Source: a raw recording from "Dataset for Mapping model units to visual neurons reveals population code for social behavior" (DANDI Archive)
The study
The authors ask how lobula columnar (LC) neuron types, which carry visual signals from the optic lobe to the central brain, together encode the sight of a female and guide male Drosophila courtship. They combine silencing of LC types, a network model and calcium imaging.

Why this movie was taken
It is one of many sessions imaging five LC types (LC6, LC11, LC12, LC15, LC17) during visual stimulation; the file does not name its type. A head-fixed 4-7 day old male on an air-supported ball faced a screen on its right showing moving spots or an animated female; stimulus identity and times are not recorded. Filmed is an optic glomerulus, the massed axon terminals of one LC type, in the right hemisphere, by single-plane two-photon imaging of GCaMP6f (brighter with calcium). Left: fluorescence. Right: smoothed rise above each pixel's 25th percentile in the clip, black 0 to white 119 raw units. 200 frames, 0-59.7 s, about 0.3 s apart, each averaging 15 raw frames. Sideways motion was corrected (up to 24 raw px); depth motion and bleaching were not. Speckle is photon noise. Scale not recorded; orientation may be rotated or mirrored. The excerpt was not chosen for its content.

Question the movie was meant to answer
Does calcium in these axon terminals change during the visual session, and if so when, where and how strongly?

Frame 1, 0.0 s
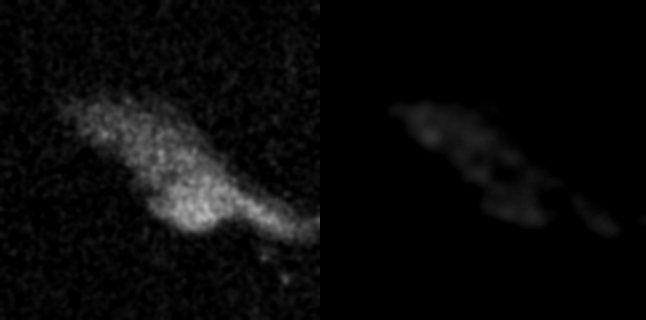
The axon terminals of one LC type are close to their calcium baseline as the clip opens. Each LC neuron collects visual input with dendrites in the lobula, from a small patch of the male's view. Its axon then joins those of its sister cells in one glomerulus, where they synapse onto central-brain neurons. Here the terminals form the elongated body, and the narrow stalk leaving it is probably the axon bundle arriving from the lobula. When a preferred object crosses the receptive fields, depolarisation should open voltage-gated calcium channels in the terminals. That calcium drives transmitter release and brightens GCaMP6f. The session asks whether spots or a female image do this, and whether the terminals respond together or in part.

Resting fluorescence is highest in the rounded lobe beside the stalk, but this need not mean more calcium there, since denser terminals, more indicator or better focus would look the same. The rise map, which removes each pixel's own baseline, is faint and patchy, but the background outside the tissue is low, so it understates the terminals. Allowing for that, the far end and the lobe are raised about equally and modestly. That could be weak ongoing activity, the tail of an earlier response, or indicator not yet bleached; one frame cannot separate these, nor tell whether a stimulus is on.

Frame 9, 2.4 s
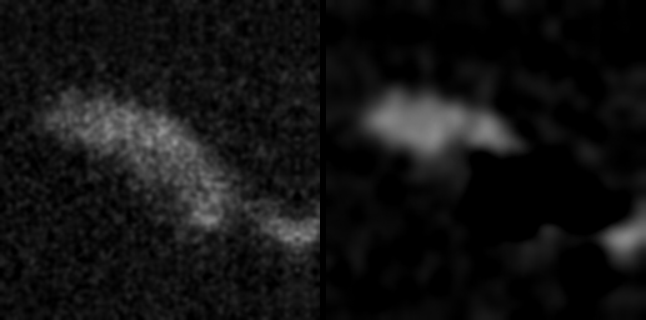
The brain has most likely shifted in depth by 2.4 s, so the imaging plane now cuts a different part of the glomerulus; a calcium response is the weaker reading of that change. Calcium may rise briefly in the lobe before it. At 0.3-0.6 s the lobe's core brightens by roughly a third of its resting level, with the outline unchanged and the stalk attached, and by 0.9-1.5 s it is back near baseline. The low background at that time makes this look fainter in the rise map than it is.

By 2.1 s the rounded lobe dims and the stalk blurs; at 2.4 s the lobe is nearly gone and the stalk is parted from the body, while the far end and outer stalk light up in the rise map. Calcium can brighten or dim terminals, but it should not redraw their outline. The lobe also falls below its own baseline just as the rise appears, as expected when one set of terminals leaves focus and another enters. The outermost stalk is partly mirrored image edge here, so its rise adds little. Head-fixed flies still walk and move the proboscis, and such effort probably pushes the brain. Some calcium entry at the far end remains possible; if the rise outlasts the return of the lobe, that case strengthens.

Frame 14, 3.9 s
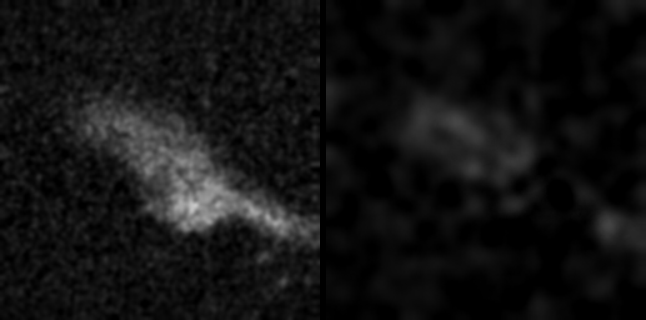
The brain settles back toward its earlier depth, and the terminals return to near baseline, so the episode now reads more firmly as movement than as a visual response. The displacement holds through 2.7 s. By 3.0 s the rounded lobe is largely back and the stalk has rejoined the body, while the rise at the far end and outer stalk drops sharply within that one step. It partly rebounds at 3.3 s, then fades to a faint patchy trace by 3.9 s, as the lobe regains its full brightness.

The earlier test was whether the rise would outlast the lobe's return. It lingers at 3.3-3.6 s, but part of the lobe's territory is still below baseline then, so the plane had probably not fully recovered. GCaMP6f decay after a small calcium influx could also leave such a tail, but would not explain the abrupt drop and rebound, nor the stalk rejoining. A weak response hidden under the movement cannot be excluded.

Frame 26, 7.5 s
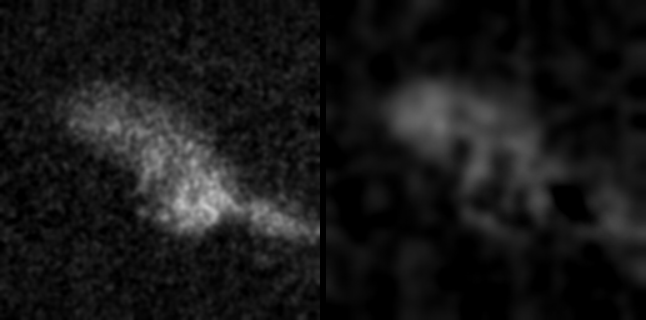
Calcium probably rises in the terminals of the rounded lobe, the clearest candidate response so far. At 4.5-5.1 s the lobe shows no rise. It brightens within one step at 5.4 s, and by 5.7 s its outer edge leads, with the lobe as a whole roughly 40% above its resting level. The body keeps its form and the stalk stays attached, unlike at 2.4 s, as expected if calcium enters terminals already in focus. By 6.6-6.9 s several bright spots, possibly single boutons, stand out along the lobe. A small depth shift bringing bright boutons into the plane remains possible.

The background outside the tissue falls just as this begins and stays at its floor until 6.6 s, so the rise map understates the signal. Stray light lost as the stimulus screen goes dark is a likely cause, which would place the lobe's rise around a change on the screen. The dip at 6.3-6.6 s is partly real, because the lobe also loses ground against the far half under the same background. It regains ground at 6.9 s, as two bursts of calcium entry could produce.

At 7.2-7.5 s the lobe rise fades, which GCaMP6f decay allows. At 7.5 s the far end brightens while the stalk junction falls below baseline, resembling the earlier displacement, so movement may have cut the lobe signal short.

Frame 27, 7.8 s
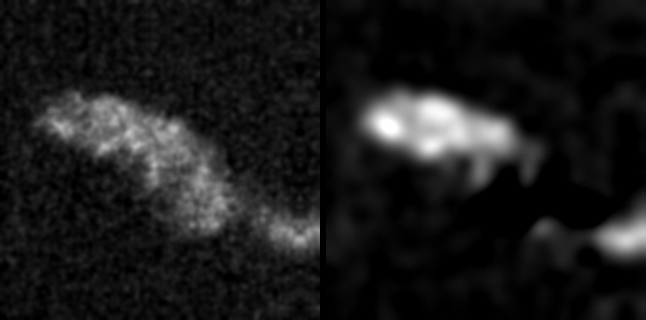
Calcium is probably raised in much of the glomerulus at 7.8 s, while the brain shifts in depth as it did at 2.4 s. The shift itself is plain: within one step the rounded lobe dims, its territory and the stalk junction fall below baseline, the stalk parts from the body, and the body becomes a slimmer arch whose far end reaches further out. Calcium entry alone would not redraw the outline, so part of the far-half rise comes from newly focused terminals.

However, the outline now closely matches that of 2.4-2.7 s, and within it the terminals are about 40% brighter, in the far half, mid-body and lobe end alike. Focus alone should have reproduced the earlier brightness. Many LC axons sharing a calcium rise would add this excess, and a rise in the lobe was under way until the plane moved. Several hot spots at the far end, absent in the earlier displacement, could then be active boutons. A slightly different plane through denser terminals is the main alternative.

The repeat of the displacement points to a recurring push, perhaps from a proboscis or leg movement, with the blurred frame at 7.5 s probably its onset.

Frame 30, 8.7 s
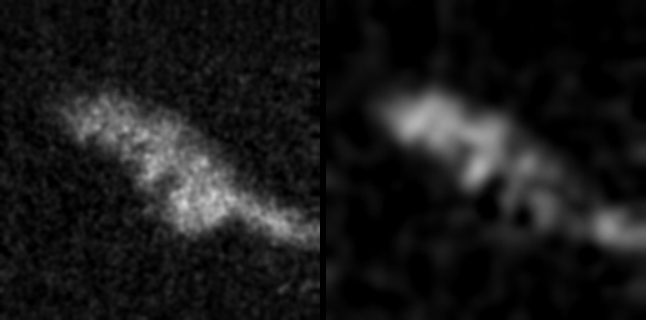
Calcium in the terminals probably stays raised through 8.4 s and begins to be cleared by 8.7 s, while the brain settles back toward its earlier depth. The plane stays mostly displaced through 8.4 s: the far half and the outer stalk keep a strong rise, while a thin stalk reconnects to the body by 8.1 s and the below-baseline patch over the lobe shrinks. By 8.7 s the far-end rise has dropped, the lobe has brightened, the stalk has thickened and the body has lost its slim arch.

Refocusing explains the returning stalk and lobe, but not the brightness that goes with them. At 8.1-8.4 s the terminals are still about 40% brighter than in the matching outline of 2.4-2.7 s. At 8.7 s they are about 25% brighter than at 3.0-3.3 s, when the plane was at a similar stage of its return. A falling excess of this kind is what GCaMP6f decay should leave.

The hot spots also shift in relative strength, the far tip fading while its neighbours hold; this could be separate boutons or a drifting plane. Focus still shapes where the rise appears, so its pattern is less secure than its presence.

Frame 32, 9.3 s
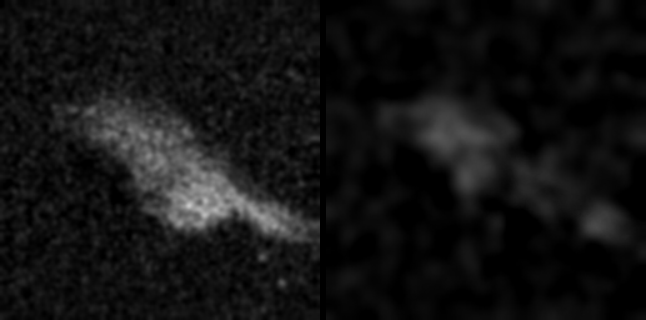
Calcium in the terminals has probably been cleared by 9.3 s, as the brain regains almost all of its earlier depth. The rise along the far half and outer stalk drops sharply by 9.0 s and fades further by 9.3 s, while the rounded lobe again stands out as the brightest part and the stalk stays joined to it. Returning focus contributes, but the overall brightness also converges: the excess over similar planes seen earlier falls from about 25% at 8.7 s to about 10% at 9.0 s and almost nothing at 9.3 s. That pace fits GCaMP6f decay once calcium entry stops.

The lobe itself shows almost no rise now that it is back in focus, so the response that began there at 5.4 s has ended rather than resumed. The faint trace left in the far half and outer stalk is probably incomplete return, though weak activity remains possible.

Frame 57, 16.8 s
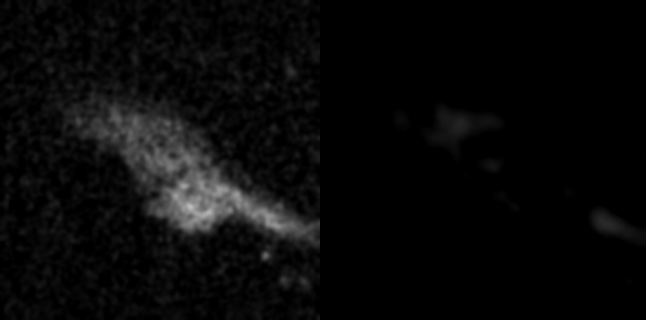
The terminals stay near their calcium baseline from 9.6 to 15.3 s, with no clear response in any part. Either nothing this LC type prefers crossed their receptive fields, or the response was too weak to see. At 10.8-11.1 s the far half and outer stalk brighten a little while the lobe and junction fall slightly below baseline, a mild displacement that passes by 11.7 s. At 12.6-12.9 s the lobe's edge brightens faintly, too little to count as a response.

At 15.6-15.9 s the far end and outer stalk brighten modestly while the stalk junction again falls below baseline. This is a milder form of the earlier displacement pattern, and a small bright spot beside the stalk vanishes too, so a slight depth shift is the likelier cause. The stalk stays attached, however, and some calcium entry at the far end is possible.

By 16.2-16.5 s that spot and the junction are back, suggesting the plane has largely returned. At 16.8 s the background has dropped again, as at 5.1-6.9 s, so the faint traces left in the far end and outer stalk understate their rise, and the fading cannot be read as calcium clearance.

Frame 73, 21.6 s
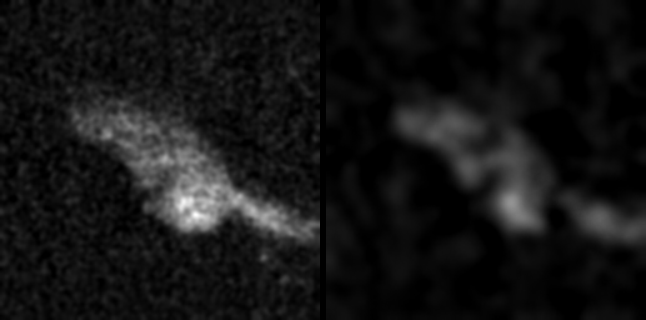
Calcium probably rises in part of the rounded lobe at 21.6 s, a second clear candidate after the episode that began at 5.4 s. The lobe's core brightens by roughly a quarter of its resting level, mostly within one step, while the body keeps its general form and the stalk stays attached. In the displacements the lobe dimmed, so that movement pattern does not explain this. If real, the uneven rise would mean that only some LC axons are strongly driven, or that their boutons are best in focus.

The weaker rise along the far half and outer stalk is harder to credit to calcium. It began at 21.3 s, when the junction was at baseline and the lobe barely raised, and at 21.6 s a narrow gap still separates the lobe from the stalk. A slight depth shift could have brightened these parts and brought brighter boutons into the lobe.

Before this, the empty map at 17.1-18.6 s reflects a very low background. The speckle in the tissue falls with it, as lost stray light would cause, probably from the stimulus screen. The terminals keep their resting pattern then, with no lobe rise like that of 5.4-6.0 s, so a dark screen does not by itself drive them strongly. With the background restored at 19.2-20.7 s, rises are only faint and patchy.

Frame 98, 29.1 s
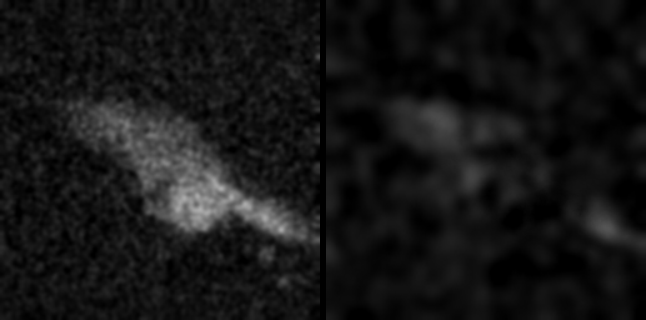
Calcium probably stays raised in many terminals at 21.9 s, before the brain shifts in depth at 22.5 s. At 21.9 s the rise spreads through the mid-body, lobe, junction and stalk, with its brightest patch now in the mid-body. The outline holds, the junction is well above baseline and the spot beside the stalk is back, so this frame does not look like a displacement and strengthens the case made at 21.6 s. By 22.2 s the rise is weaker, as clearance or a moving plane would allow.

At 22.5-22.8 s the far end and outer stalk brighten while the lobe dims, and much of it and the stalk junction fall below baseline. GCaMP6f decay would return the lobe to baseline, not take it lower. The stalk stays attached, so this shift is probably smaller than those at 2.4 and 7.8 s.

Both of the clearer lobe rises have now come just before a displacement. Bright boutons passing through focus as movement starts could contribute, or these LC terminals may be active around the time the fly moves; two cases cannot decide.

By 24.0 s the lobe and the spot are back, and at 25.2 s the terminals are near calcium baseline. The weak, changing patches from 25.8 s show no sustained response; those in the far end and outer stalk at 28.8-29.1 s resemble another slight depth shift.

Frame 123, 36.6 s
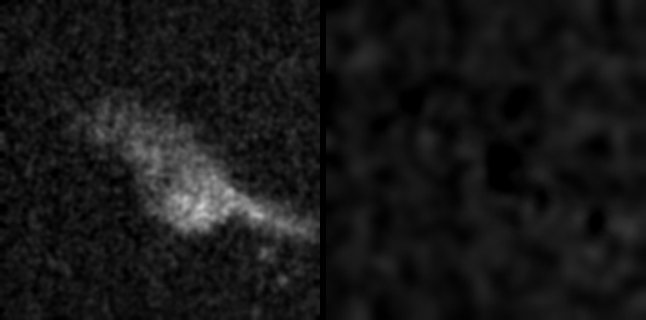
The brain probably moves the opposite way in depth around 31.5 s, then swings back, and the terminals show no convincing calcium response over this interval. From 30.3 to 31.5 s the far half dims and falls well below baseline, as does most of the stalk, while the lobe keeps its brightness, with a weak rise at its edge. An extra spot appears below the stalk as well. Inhibition could lower terminal calcium, but would hardly bring a new structure into view, so focus loss is likelier.

By 33.0-33.3 s the far half is back and slightly raised, the stalk is broad and blurred, and part of the lobe and the stalk junction are below baseline, a mild form of the earlier displacement. It repeats for one step at 34.5 s, when the junction and part of the lobe drop below baseline and the spot beside the stalk fades. The plane thus seems to swing both ways. This shows that movement can slightly brighten the lobe, though the candidates at 5.4-6.9 and 21.6-21.9 s lacked this collapse of the far half.

The faint rises near the stalk junction at 34.2 and 35.4 s are gone by 36.6 s, with terminals near baseline.

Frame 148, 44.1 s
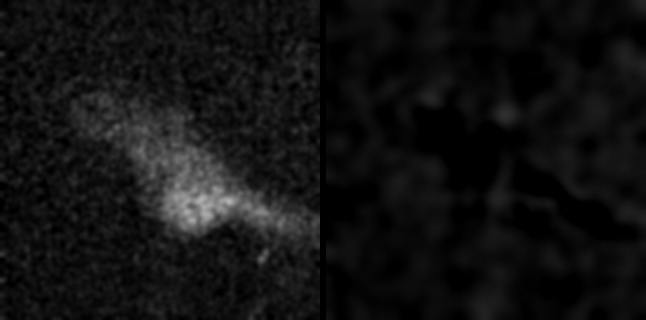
Calcium may rise weakly in several terminals around 37.8 s, before the brain probably drifts in depth again, the opposite way from the 2.4 and 7.8 s shifts. At 37.8 s the stalk side of the lobe, the mid-body and the stalk brighten modestly together. The outline and the small spots beside the stalk barely change, and no large part of the body falls below baseline, so this fits shared calcium entry better than the earlier candidates, though a slight focus change could do the same. By 39.0 s only a patch at the lobe edge remains, and it is gone at 40.2 s.

By 41.7 s the far half and stalk fall well below baseline while the lobe stays bright with a small rise at its edge, much as at 31.5 s. Because that rise comes with focus loss elsewhere, it is weak evidence for calcium. Inhibition or bleaching could contribute to the dimming, but bleaching cannot explain the partial return of the far end at 44.1 s, where the stalk is still blurred.

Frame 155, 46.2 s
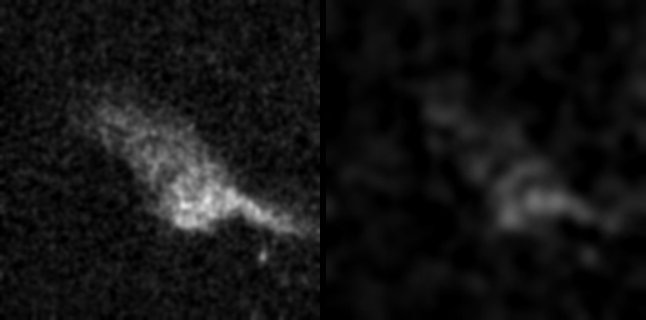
Calcium probably rises in the terminals of the rounded lobe and in the axons where the stalk joins it at 46.2 s. First the plane recovers: by 44.4 s the far half and stalk are back at baseline, too abruptly for release from inhibition to be the simplest reading, which supports the drift inferred at 41.7-44.1 s. From 44.7 to 45.9 s the rises are faint and change place between frames, including a brief spot near the junction at 45.0 s.

Then, within one step, the lobe, junction and inner stalk brighten together, with a weaker rise toward the far end. The lobe gains about a fifth of its resting level, less than at 5.7 s, but the conditions are cleaner: the background is steady, the outline holds, the spot beside the stalk stays, and the junction rises, whereas it fell in the 2.4 and 7.8 s displacements. This resembles 37.8 s but is stronger, as shared visual drive to many LC axons could produce. However, the stalk also looks narrower and crisper, so sharper focus may contribute. Decay with an unchanged outline would strengthen the calcium reading.

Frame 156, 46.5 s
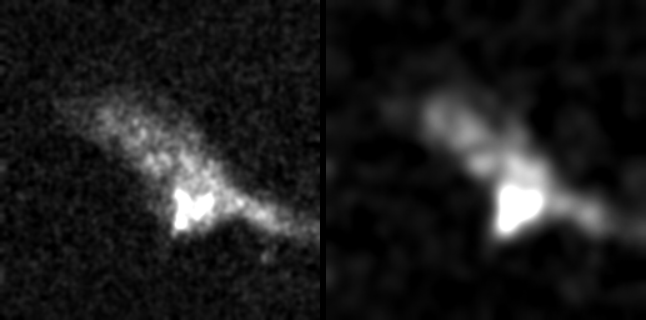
Calcium most likely surges into a compact group of terminals in the rounded lobe, the strongest candidate response so far. Within one 0.3 s step this patch goes from a weak rise to the top of the display range, so its true size cannot be read. The lobe as a whole gains at least 75% of its resting level, well beyond any earlier rise. No earlier displacement made the lobe this bright; the large ones dimmed it. Voltage-gated channels opening in strongly driven terminals could load GCaMP6f this fast, which makes 46.2 s the probable onset.

The patch has a sharp edge inside the lobe, and the lobe's outer margin hardly changes, so the drive is uneven: perhaps one or a few LC axons fire hard while their sisters respond weakly. The moderate rise in the mid-body, far half and stalk could be that weaker response. However, the spot beside the stalk has faded, so a small depth shift is probably mixed in. A very bright structure moving into focus remains possible; gradual decay in place would favour calcium.

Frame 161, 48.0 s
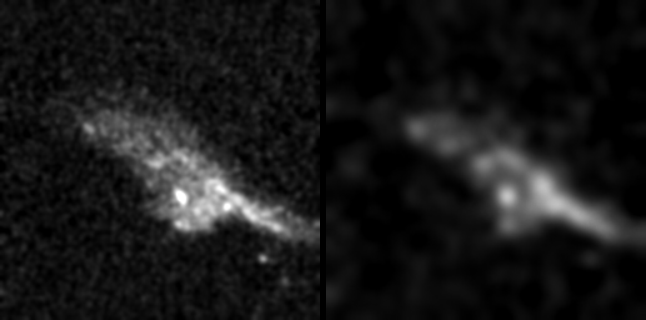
Calcium is most likely being cleared from the lobe terminals after a real response, as the decay test set at 46.5 s is largely met there, while the axons at the junction stay bright. The lobe patch stays at the top of the display range at 46.8 s, while the mid-body and far half brighten too, so many axons probably share the drive, though unequally. The lobe, mid-body and far half then fall to less than half their peak by 48.0 s, a plausible rate for GCaMP6f as pumps and buffers remove calcium. Through this the body keeps its outline and the stalk stays attached, unlike in the 2.4 and 7.8 s displacements.

The decay is not clean. The lobe drops at 47.1 s and its bright shapes partly return at 47.4 s. The spot beside the stalk is faint from 46.5 to 47.7 s and back at 48.0 s, so a small depth shift probably distorts the time course.

The junction and stalk do not follow the lobe. The junction reaches its high level later, by 46.8 s, and has lost little of it at 48.0 s. Prolonged firing of some axons could do this, as could sharper focus on the stalk. In the lobe itself the rise persists mainly in one compact spot, perhaps a bouton still active or slow to clear.

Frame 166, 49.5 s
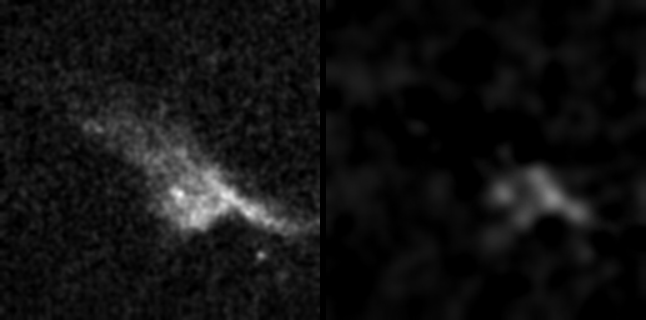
Calcium in the LC terminals probably stays raised until about 48.9 s, then returns most of the way to baseline. At 48.6 s the lobe, mid-body, junction and stalk regain strength after a lower level at 48.0-48.3 s, and the junction reaches its highest level of the episode. Renewed visual drive could top up calcium in many axons, but such a brief dip and rebound fits small focus changes equally well.

The stalk and junction have now stayed bright for more than 2 s, longer than GCaMP6f should take to decay after one brief influx. Either those axons keep firing or sharper focus holds their signal up.

From 48.9 to 49.5 s the far half fades first and the outer stalk follows, leaving a weaker rise in the lobe spot, junction and inner stalk. Decay explains much of this, since the body stays attached to the stalk. However, the far half and outer stalk look faint while the lobe stays bright, so a drift like that at 31.5 and 41.7 s may be starting.

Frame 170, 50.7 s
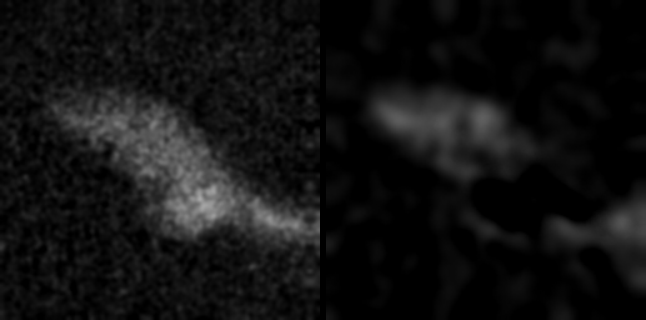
The brain has most likely shifted in depth again by 50.7 s, in the direction of the 2.4 and 7.8 s displacements. Within one step the far half of the terminals and the outer stalk rise, while much of the lobe and the junction fall below baseline. The body's far end also reaches further out, the stalk nearly parts from it, and the spot beside the stalk vanishes. Calcium clearance would not carry the junction below baseline or redraw this outline. The terminals are no brighter than in earlier mild displacements, so nothing here calls for extra calcium, unlike at 7.8 s.

Until then the junction stays raised but weakens, narrowing to a compact spot at 50.1 s, while the lobe spot fades after 49.8 s. Continued firing with slow decline is possible, but roughly 4 s of junction signal ending with a focus change suggests that focus sustained part of it. The drift I suspected at 49.5 s did not continue: the far half recovers by 50.4 s.

The surge at 46.5 s has now also been followed by a displacement. The brain shifts so often, however, that a gap of about 4 s could easily be chance; the near-immediate shifts after the earlier candidates link calcium and movement more closely. The lobe surge, with its decay in place, is still the best evidence for calcium.

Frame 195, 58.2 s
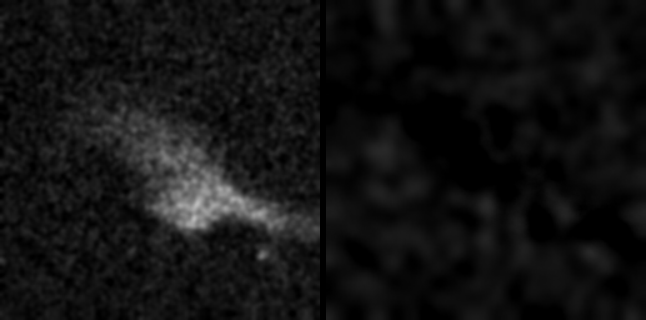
The brain has most likely returned to its earlier depth by 51.9 s, with the lobe, stalk and spots beside it restored. The terminals then stay near calcium baseline, with no repeat of the 46.5 s surge. The faint traces in the junction at 51.9 s and the mid-body at 53.1-54.6 s change place, so they show no sustained response.

At 55.8 s the far half, mid-body and outer stalk brighten modestly together. Weak calcium entry shared by many LC axons could do this, as at 37.8 s, and the spots beside the stalk stay visible. However, the far half and outer stalk also brighten in mild displacements, so a small depth change fits equally well. The rise is gone at 57.0 s, which decay or refocusing allows.

By 58.2 s much of the far half, mid-body and stalk lies below baseline while the lobe keeps its form, resembling the opposite drift at 31.5 and 41.7 s. Inhibition remains possible, but bleaching alone is unlikely, since these parts were bright at 55.8 s.

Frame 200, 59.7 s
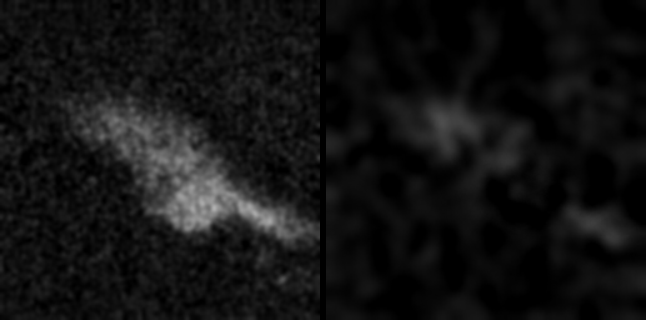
The brain has most likely swung through its earlier depth and briefly out the other side, so these last changes in the terminals look like movement rather than a visual response. The far half, below baseline at 58.2 s, is close to it again at 58.5 s and slightly above by 59.1 s. It then rises with the outer stalk at 59.4 s, while much of the lobe and the junction fall below baseline and the stalk nearly parts. By 59.7 s lobe and stalk are rejoined and the rise is weaker, too fast for GCaMP6f decay alone. The brightness at 59.4 s is no more than in earlier displacements at a similar plane, so extra calcium is not needed. This milder repeat of 2.4 s favours drift over inhibition for the dimming at 58.2 s.

A compact lobe spot brightens only at 58.8 s; it could be a bouton firing or passing through focus.

Over the clip, the lobe surge at 46.5 s is the strongest evidence for calcium entry. The episode from 5.4 to about 9 s comes next, since the terminals outshone their own earlier image even in the displaced plane, and the rise at 21.6-21.9 s is weaker but similar in kind. Without stimulus times, none can be tied to a spot, a female image or the fly's own movement.

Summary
LC neurons gather visual input in the lobula and send axons into one glomerulus. There, depolarisation should admit calcium, which drives transmitter release and brightens GCaMP6f. For most of the minute these terminals stay near baseline. Depth shifts recur, at 2.1-3.3, 7.5-8.7, 22.5-22.8, 50.7 and 59.4 s and more mildly elsewhere: the far half and outer stalk brighten while the rounded lobe and stalk junction fall below baseline and the outline changes. Around 31.5, 41.7 and 58.2 s the plane probably moves the opposite way.

The best calcium response begins at 46.2 s. A compact group of lobe terminals reaches the top of the display range at 46.5-46.8 s, with weaker rises in the mid-body, far half and stalk. The lobe falls to less than half its peak by 48.0 s, while the junction stays high until 49.2 s and raised until about 50.4 s. A second probable response starts in the lobe at 5.4 s and seems to outlast the shift at 7.8 s, since the terminals are then about 40% brighter than in the matching plane at 2.4-2.7 s; it is gone by about 9.3 s. Smaller rises at 21.6-21.9 s and, least securely, 0.3-0.6 s keep the outline unchanged.

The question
The movie answers partly. Calcium probably rises most strongly from 46.2 s, peaking at 46.5-46.8 s in part of the lobe and spreading more weakly through the body and stalk. The frames at 46.2-48.0 s show this best, because the body keeps its outline and the stalk stays attached while the lobe signal falls. The lobe gains at least 75% of its resting level, a lower limit because the display saturates. The lobe gains about 40% at 5.7 s and 25% at 21.6 s. The far-half rise at 7.8-8.7 s mixes a depth shift with a probable calcium rise, so its pattern should not be read as where calcium entered. Weak responses could be hidden by depth motion. Without stimulus times, visual drive cannot be shown. The background falls for just under 2 s at 5.1-6.9 and 16.8-18.6 s, probably as the screen goes dark; similar dips occur in other flies' recordings. Only the first coincides with a clear lobe rise.

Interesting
1. The surge at 46.5 s is confined to a sharply edged part of the lobe, and a compact spot remains at 48.0 s. A few LC axons may be driven harder than their sisters, or boutons may differ in calcium entry. The patch need not mark a place in the male's view, since most LC types show no clear retinotopy within their glomerulus (PMC5293491). Moderately sure it is uneven, unsure why. Test: volumetric imaging of sparsely labelled axons while mapping receptive fields.

2. The rises at 5.4-7.2 and 21.6-22.2 s each run into a displacement within 0.3 s. LC activity may accompany movement, stimuli may trigger movement, or focus may create the link. The roughly 4 s lag after 46.5 s adds little, because about half of all moments in the clip are followed by some shift within that time. Low confidence, with two cases. Test: film legs and proboscis, co-express a calcium-insensitive red marker, and compare darkness with visual stimulation.

3. The junction and stalk stay bright for about 4 s from 46.2 s, and the junction is highest at 48.6 s, when the lobe has lost half its rise. Axons may keep firing or clear calcium slowly, but sharper focus probably contributes. Low confidence. Test: image axons and boutons together with the red marker, plus voltage imaging.

